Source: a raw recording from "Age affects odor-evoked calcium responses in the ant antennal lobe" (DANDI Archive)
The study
The authors image odour-evoked calcium signals in the antennal lobe of living clonal raider ants (Ooceraea biroi), giving general odorants, alarm pheromones or paraffin oil solvent, to ask whether odour coding differs between young, nurse-like ants (about two weeks old) and older, forager-like ants (about two months old).

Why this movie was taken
It is one of many trials in that collection, not chosen for its content. A 61-day-old worker (clonal line B; ie1-DsRed, ObirOrco-QF2, 15xQUAS-GCaMP6s) receives 3% 4-methyl-3-heptanone, an alarm pheromone, triggered from 2.4 to 7.4 s. GCaMP6s reports calcium in Orco-positive olfactory sensory axons in the glomeruli. Two-photon, right antennal lobe; up is lateral, right anterior. Top row: mean of 4 planes 25-70 µm deep; bottom row: 4 planes 85-130 µm. Left: fluorescence; right: dF/F against the first 3 volumes (dark grey no change, brighter a rise, black a fall). 40 volumes, 1.21 s apart, 0 to 47.18 s; 0.385 µm per pixel. Only 8 of 33 planes are used, so some glomeruli are missed. Planes are aligned in x and y only: depth shifts can give flicker or lobe-wide mottling, and bleaching is uncorrected.

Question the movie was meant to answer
Does calcium in the antennal lobe change around the odour presentation in this older ant, and if so where, when and how strongly?

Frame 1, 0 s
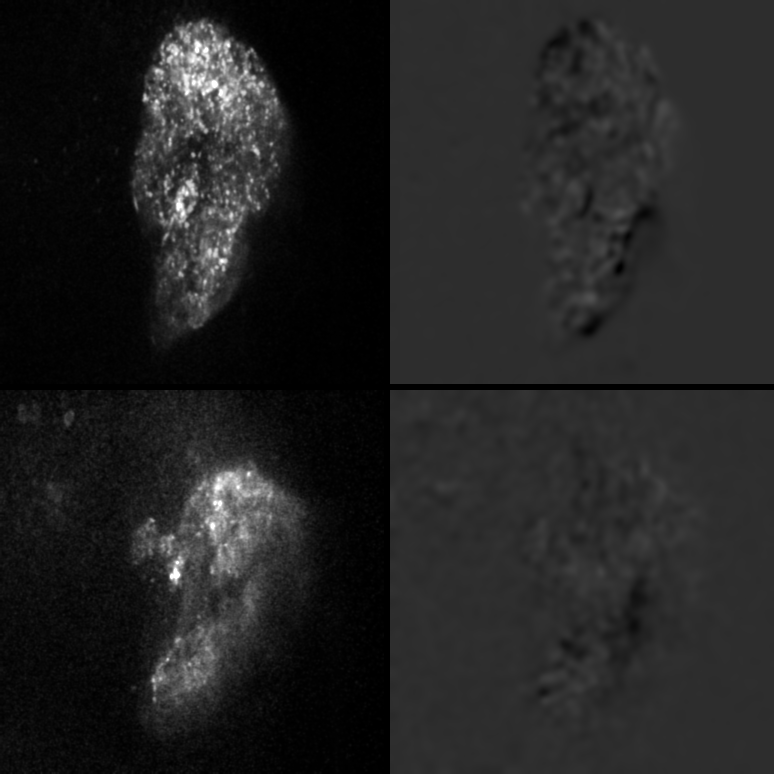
The antennal lobe is at rest, about two seconds before 4-methyl-3-heptanone is triggered. Each olfactory sensory neuron in the antenna typically expresses one odorant receptor together with the co-receptor Orco, and its axon ends in a glomerulus with axons of the same receptor type. Odour binding opens the receptor-Orco channel, spikes travel to the lobe, and calcium enters the terminals and drives transmitter release onto projection neurons and local interneurons. GCaMP6s sits only in the Orco-positive axons, so this trial asks which sensory inputs an alarm pheromone recruits in an old, probably forager-like worker.

Resting fluorescence already outlines the neuropil: terminals pack the superficial lobe as dense puncta, brightest laterally, while in the deeper planes labelled axons fill a lateral cap, a medial lobule and a small posterior cluster. These differences probably reflect axon density and GCaMP level as much as resting calcium, so brightness alone does not mark an active glomerulus.

No glomerulus stands out in dF/F, which is near baseline, partly because this volume belongs to the reference. The dark streaks along the anterior-medial border of the lobe follow its edge rather than a glomerulus, so slight tissue movement explains them better than falling calcium.

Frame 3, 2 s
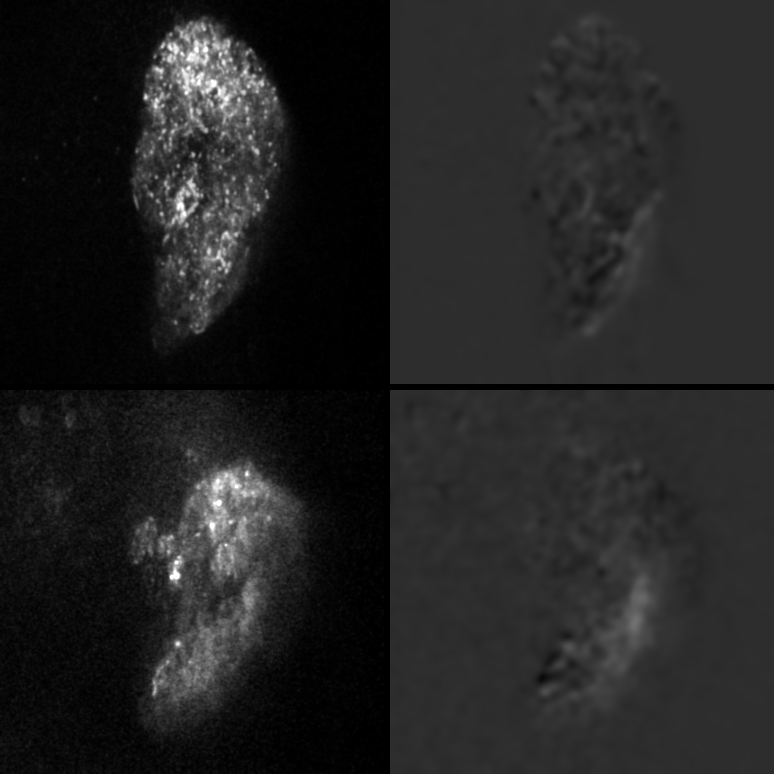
The lobe probably shifted or flexed slightly as the odour was triggered, and its sensory axons show no clear calcium response yet. A crescent along the anterior-medial margin of the deeper neuropil, darkest at 1 s, is now the brightest region in dF/F. In the superficial planes a thin bright rim follows the same margin, with a dark strip just inside it, and the medial lobe's outline fills out anteriorly. Paired gain and loss along an edge fits tissue moving through the imaged planes, perhaps driven by haemolymph or muscle, better than one glomerulus filling with calcium.

An early response in the deep margin cannot be ruled out, because this volume begins almost exactly at the trigger. Vapour must still reach the antenna, and GCaMP6s rises over hundreds of milliseconds. This volume is also the last of the three reference volumes, so any real rise here would be partly subtracted. Persistence in one place would argue for calcium, and reversal for motion.

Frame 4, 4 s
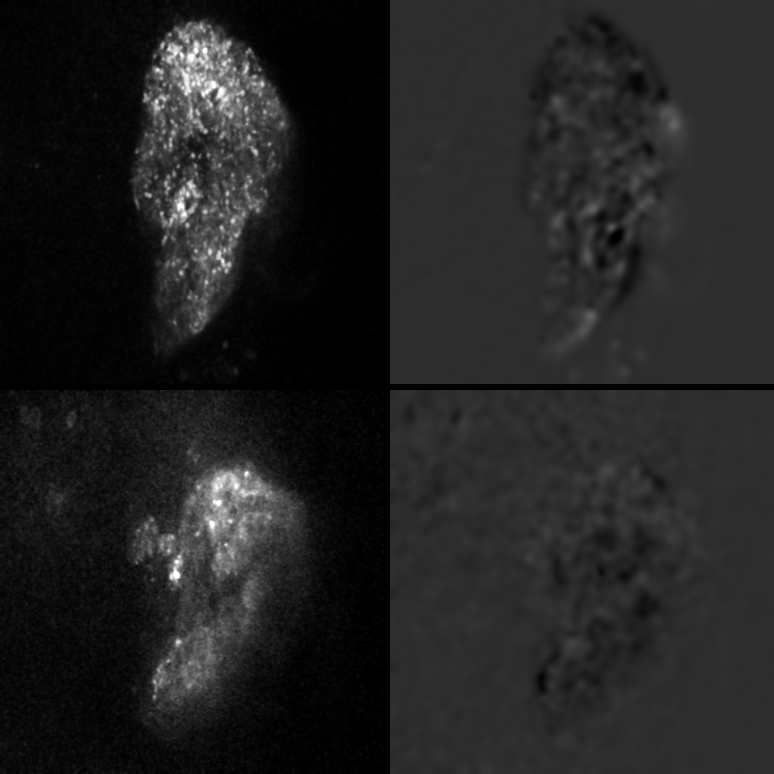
The olfactory sensory axons still show no convincing odour response about 1.2 s into the trigger. The deep anterior-medial crescent has vanished and the same margin is now slightly below baseline. Calcium-bound GCaMP6s in a stimulated glomerulus would probably not fall this fast with odour still being delivered, so the reversal favours tissue movement.

The lobe now seems to sit differently in the superficial planes. Its anterior-medial margin is drawn in, faint puncta appear beyond the medial tip, and dF/F mixes small gains and losses across the neuropil, as expected when individual terminals move in or out of the planes. Muscle or haemolymph movement could do this. Movement was already suspected before the trigger, so it need not be a reaction to the pheromone.

One compact rise is new, at the superficial anterior edge, where the outline also bulges slightly. It could be a glomerulus starting to respond: earlier imaging in this species found that alarm pheromones activate only a few. Its place on a moving edge makes displacement equally likely unless it persists.

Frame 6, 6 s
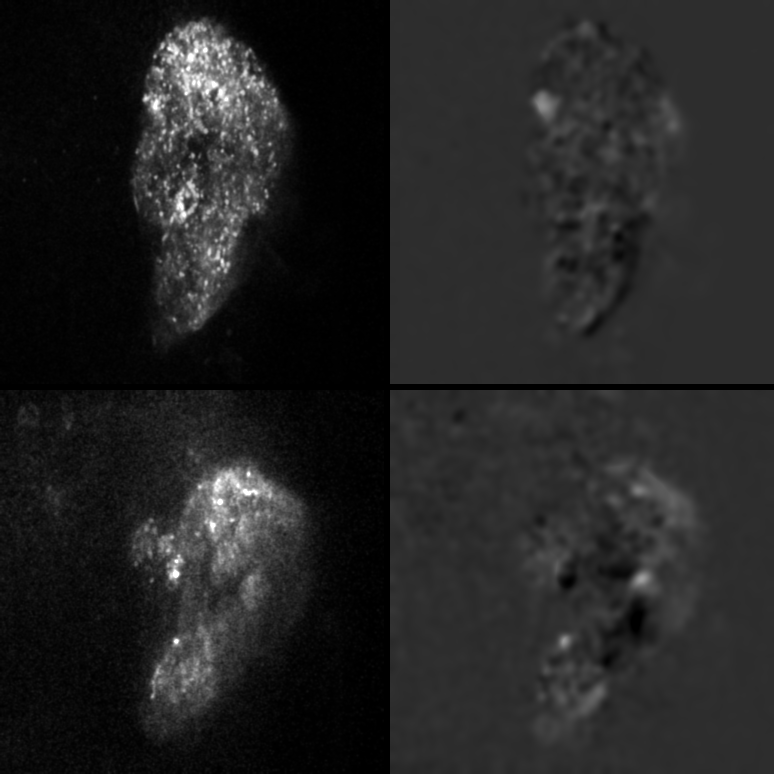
Sensory axons in one small superficial glomerulus are probably responding to the alarm pheromone, and a second, deep site may be joining them. A compact patch at the posterior edge of the lateral half of the lobe was near baseline at 4 s, rose to about +18% at 5 s and +43% at 6 s, with its puncta visibly brighter in raw fluorescence. Its growth in one place during odour delivery, without a matching dark partner, fits calcium accumulating in terminals that share a receptor. The first visible rise, roughly 2.4 s after the trigger, would include vapour travel and GCaMP6s rise time.

In the deep planes a compact spot at the anterior margin jumps from near baseline at 5 s to about +44% at 6 s, and a small patch brightens there in raw fluorescence. It could be another responding glomerulus. The dark tissue beside it is a weak objection, because that margin was briefly bright in the last reference volume, which makes it look darker now. Meanwhile the anterior-lateral margin and medial lobule gain signal and the lobule looks rounder, so the lobe has probably also shifted in depth, which could hide or mimic deep responses.

The superficial anterior-edge candidate persists but has thinned into a rim, so it remains ambiguous.

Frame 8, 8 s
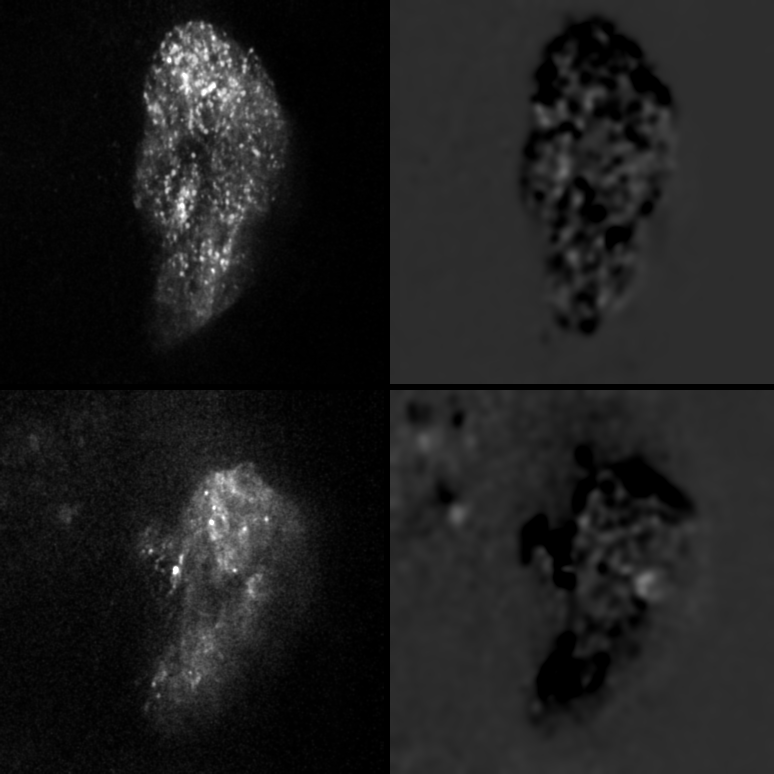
The brain most likely jerked in depth just after the odour ended, hiding what the superficial sensory axons are doing now. Just before, at 7 s, the small posterior glomerulus climbed to about +65% in the same place while its surroundings stayed near baseline, strengthening the case for a calcium response. The superficial anterior-edge candidate faded meanwhile, so it was probably displacement.

By 8 s dF/F has dropped in patches across both depths. Widespread inhibition of the terminals could lower calcium, but it would not rearrange anatomy: the ring of puncta in the superficial lobe has collapsed into a streak, the deep medial lobule and posterior cluster have thinned, and spots outside the lobe have been replaced by others nearby. The ant may have contracted head muscles; whether the pheromone provoked this cannot be told from one trial.

The responding glomerulus no longer stands out, but this cannot be read as calcium clearance. The deep anterior spot, in contrast, holds at about +30% through the jerk while much of the tissue around it darkens. That makes it a stronger candidate for a second response, although its borders shift with the tissue.

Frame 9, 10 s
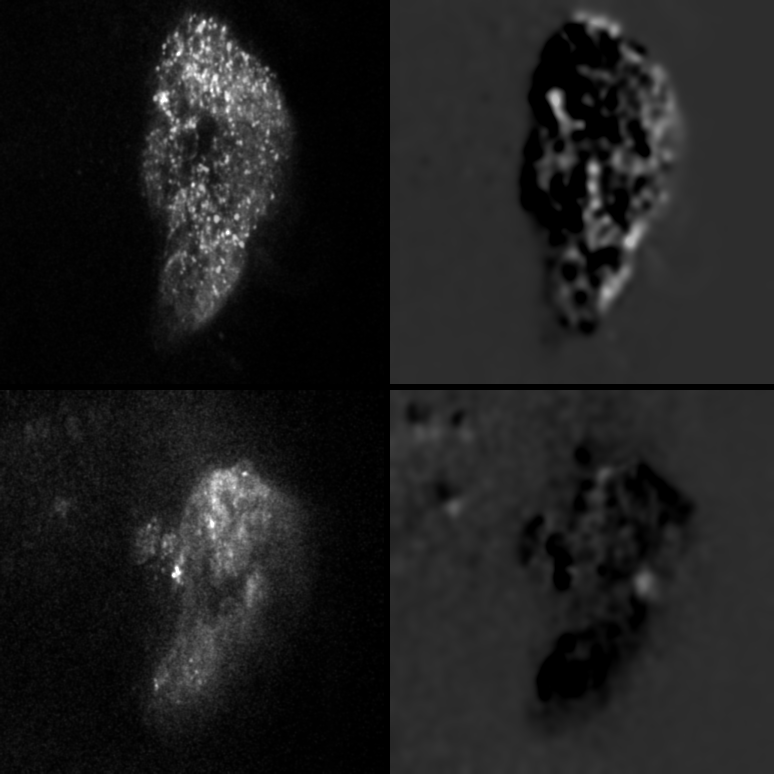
The lobe is still displaced about two seconds after the odour command ended, and its superficial part has probably tilted or slid further. Superficial dF/F now gains along the anterior margin and loses along the posterior one, and the raw outline has moved the same way, with different puncta and a dark central gap in view. Calcium rising on one side and falling on the other would not move that outline.

One compact, branched group of terminals is bright again at the posterior edge of the lateral half, about 6 µm anterior to the earlier responding glomerulus, with bright puncta in raw fluorescence. The offset is in the direction the lobe has moved, so it may be that glomerulus returning to the imaged planes with calcium still raised, since GCaMP6s decays slowly and vapour can linger. New puncta entering the plane could look the same.

The deep planes have partly recovered: the posterior cluster reappears and lateral losses ease, supporting displacement over inhibition. The medial lobule remains low, and the deep anterior spot holds almost steady.

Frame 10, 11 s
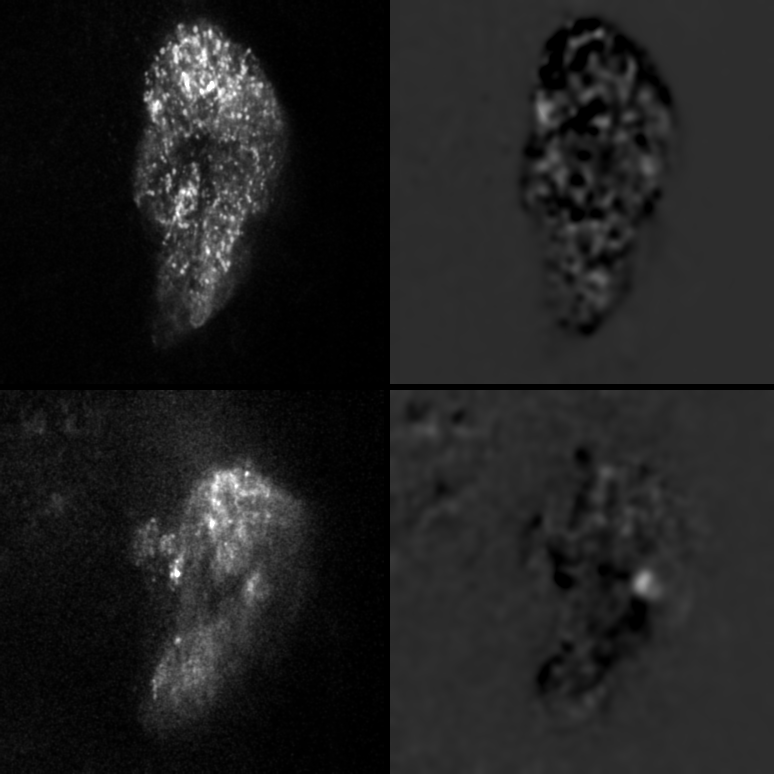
The antennal lobe is settling back toward its resting position, and two sites of raised axonal signal remain about 3.5 s after the odour command ended. The superficial anterior gain and posterior loss have given way to fine mixed mottling. The deep medial lobule, strongly below baseline at 10 s, has largely recovered as its outline fills out. Recovery this fast and this closely tied to position supports displacement over inhibition of the terminals.

The deep anterior focus has brightened into a compact patch of about +53%, matched by a small bright patch in raw fluorescence. Its rise while neighbouring tissue nears baseline makes a glomerulus with lingering calcium more plausible. A dark strip just medial to it leaves some residual shift possible, but that strip is far weaker than the focus once the displaced 2 s reference volume is set aside.

At the superficial posterior edge, the bright terminals have moved with the lobe's outline and look compact again, consistent with the earlier responding glomerulus still holding calcium, more weakly.

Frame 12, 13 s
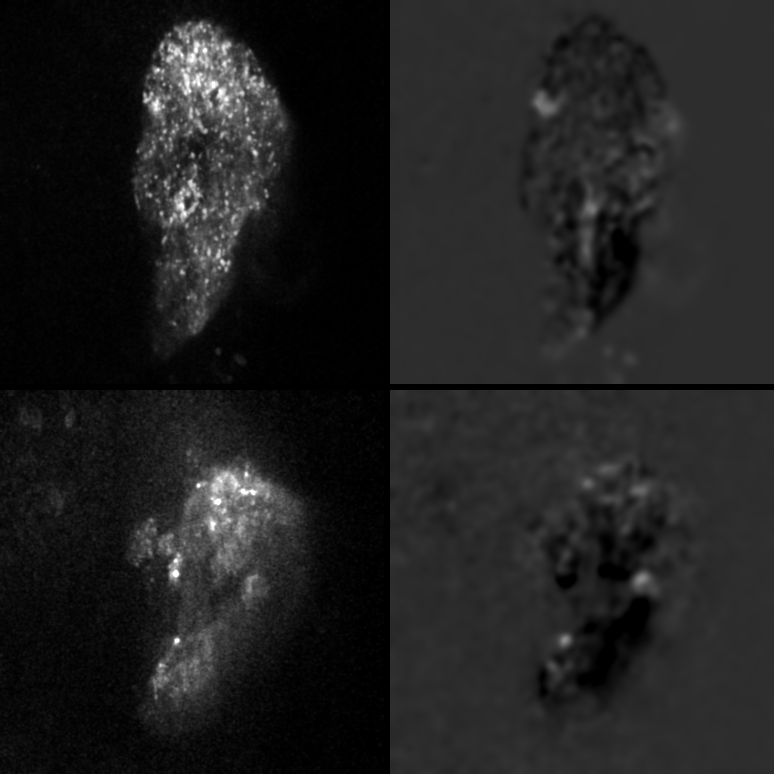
The posterior glomerulus most likely still holds raised calcium nearly 6 s after the odour command ended. By 12 s the surrounding superficial lateral neuropil has settled close to baseline, and at 13 s this one compact patch still stands out, with bright terminals at the same place in raw fluorescence. Persistence while its neighbours flatten strengthens the case for a receptor-specific response. GCaMP6s decay alone would probably not last this long, so lingering vapour or continued firing of these neurons is likely.

The medial lobe, in contrast, moves again. The loss along its deep anterior edge widens from 12 s, and at 13 s its superficial anterior side drops out too, while its outline narrows and faint spots appear beyond its tip, as at 4 s. Together these favour movement over falling calcium.

The deep anterior focus stays in place but dims. Calcium may be clearing there, but the growing loss beside it means displacement could also explain the dimming.

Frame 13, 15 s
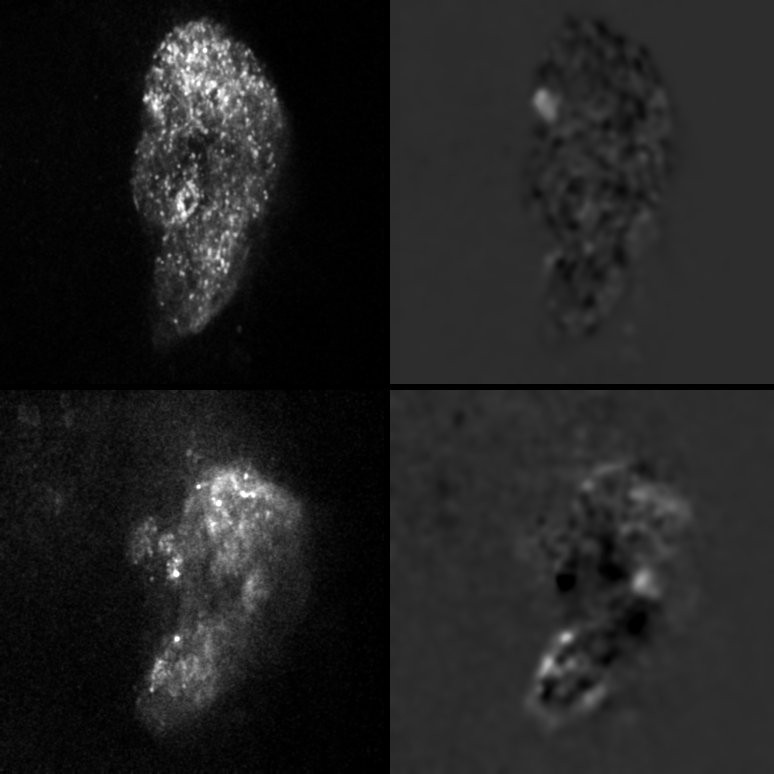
The posterior glomerulus still holds raised calcium about 7 s after the odour command ended, and it now stands almost alone in the superficial lobe. The superficial medial lobe has refilled anteriorly and most of its deep loss has lifted within one volume, leaving fine mottling. The glomerulus kept its place and became slightly fuller through this movement, so displacement is a poor explanation for it. Sustained input from its receptor neurons, perhaps from lingering pheromone, remains likely.

The deep anterior focus has risen again, from about +32% at 13 s to +51%, so its dimming then was probably displacement rather than calcium clearing. It has kept its place since 6 s, through a jerk and a partial realignment, while the tissue around it changed repeatedly. That favours a second responding glomerulus, though movement still modulates its brightness.

The deep planes have not fully realigned. The medial lobule gains along its borders while its interior stays mixed, and a diffuse gain covers the anterior-lateral shoulder. Rims and broad shading fit a residual depth shift better than newly recruited axons.

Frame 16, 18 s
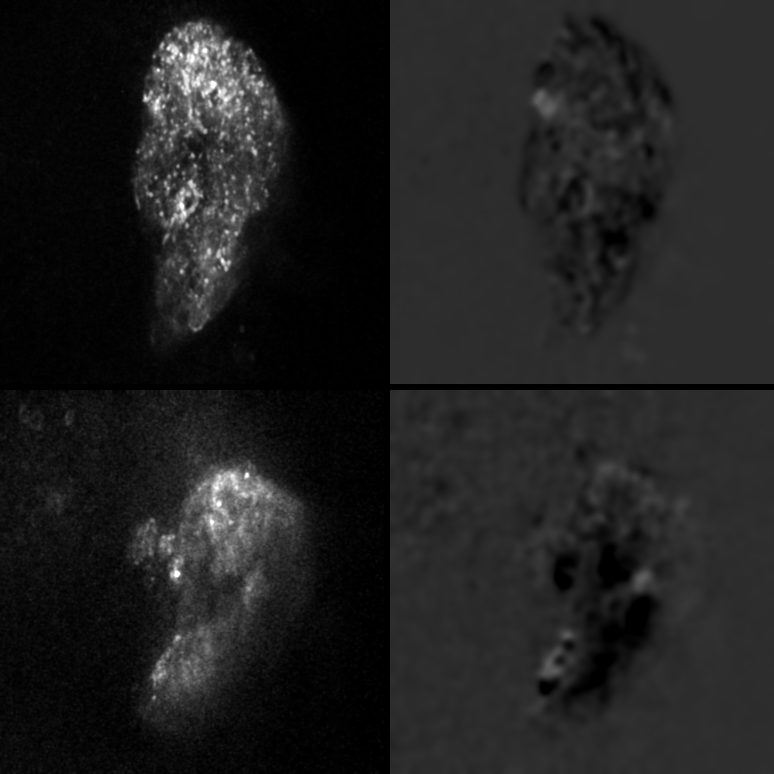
The posterior glomerulus kept its raised calcium until at least 17 s, almost 10 s after the odour command ended. Its weaker signal at 18 s cannot yet be read as clearance, because the lobe moved again in that same step. The superficial anterior-medial outline is drawn inward, a dark patch opens just lateral to the glomerulus, and several bright deep puncta disappear while ring-like profiles outside the lobe sharpen. A change in depth explains these together better than falling calcium.

The deep anterior focus also stayed bright through 17 s and dimmed at 18 s. Two sites at different depths fading together, as the anterior-lateral shoulder gain disappears, suggests shared displacement, although calcium could be declining underneath.

The loss beside the deep focus has grown again since 15 s and now extends into the medial lobule, while the focus itself stayed bright for most of that time. The two therefore do not simply mirror each other, as tissue sliding past the planes would make them do. Slow drift, with some bleaching, could explain the spread; inhibition of these terminals is possible but not shown.

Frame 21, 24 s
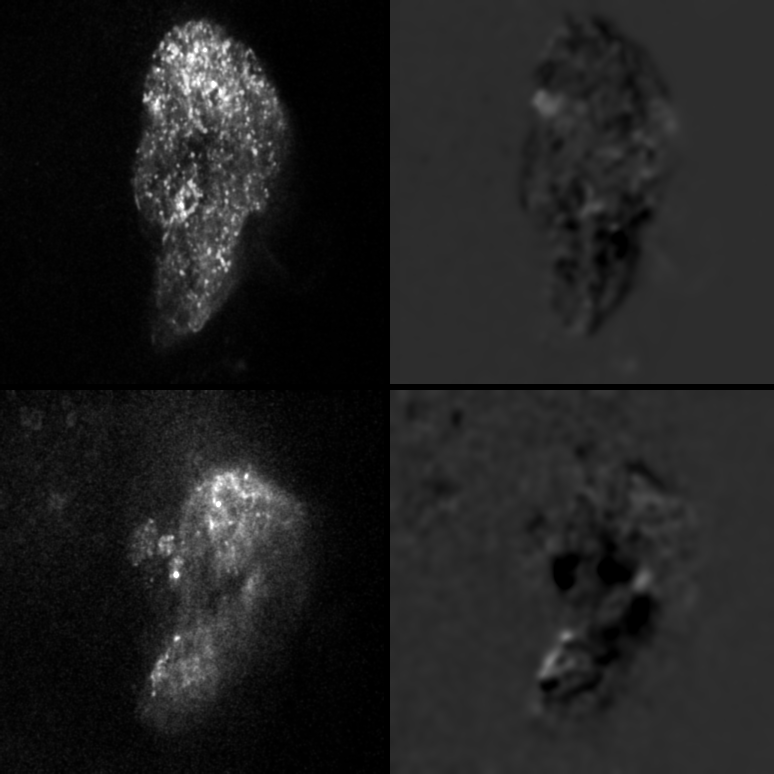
The posterior glomerulus probably still holds raised calcium nearly 17 s after the odour command ended. Its signal recovered over 19-21 s and stayed strong at 23 s, so the dip at 18 s was not clearance; the weaker patch at 24 s is a similar dip. Lingering pheromone or prolonged firing could sustain it, but the lobe has not fully realigned, so a lasting offset may now contribute.

The deep anterior focus also persists, at about +38% at 23 s, and dims at 24 s, when the posterior patch dims too. Shared movement explains the paired dip best.

The medial lobule was mostly below baseline at 19 s, then regained signal along its posterior side within one volume, which fits movement better than new recruitment. Two compact deep losses, one beside the posterior cluster and one just posterior to the focus, have instead held their places since about 12 s. Terminals displaced out of the sampled depths could explain such stable losses; sustained inhibition or lowered firing remains possible.

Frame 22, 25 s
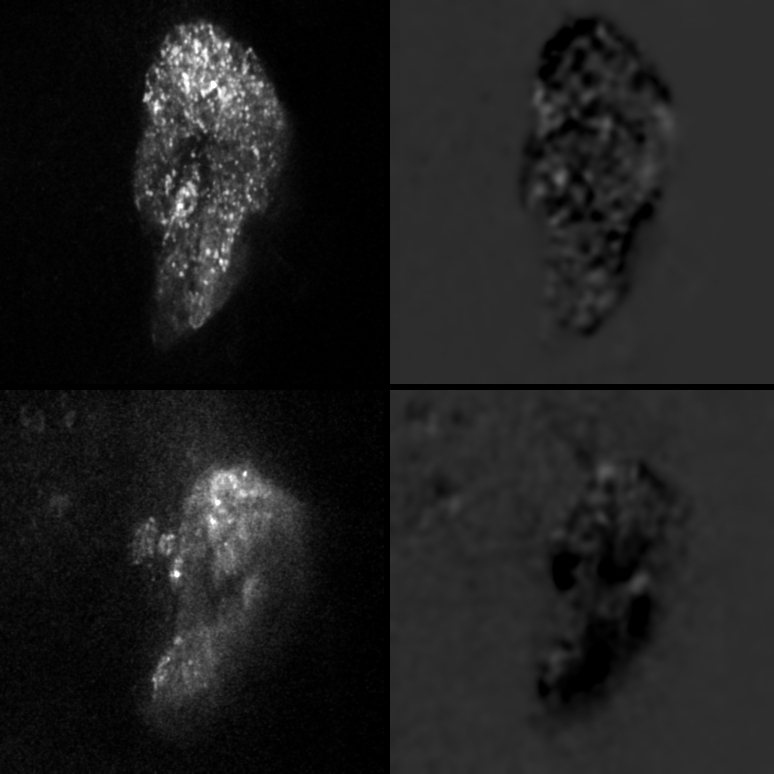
The lobe has tilted or shifted in depth again, so the posterior glomerulus's disappearance at 25 s cannot be read as calcium clearing. Its compact dF/F patch is reduced to a faint streak in one step, while the surrounding superficial lateral neuropil breaks into fine gains and losses and its puncta rearrange in raw fluorescence. The superficial medial lobe does the opposite: its broad loss at 24 s fills back toward baseline. Opposite changes at the two ends fit a tilt better than lobe-wide inhibition of the terminals.

The deep medial lobule loses most of its anterior half as its raw outline narrows, and the gain along its posterior side fades, which supports the earlier reading that this gain came from movement.

The deep anterior focus persists but is dimmer, still wedged between losses, so it remains provisional. The two compact deep losses hold their places, consistent with a lasting offset from the reference position, although sustained lower firing is not excluded.

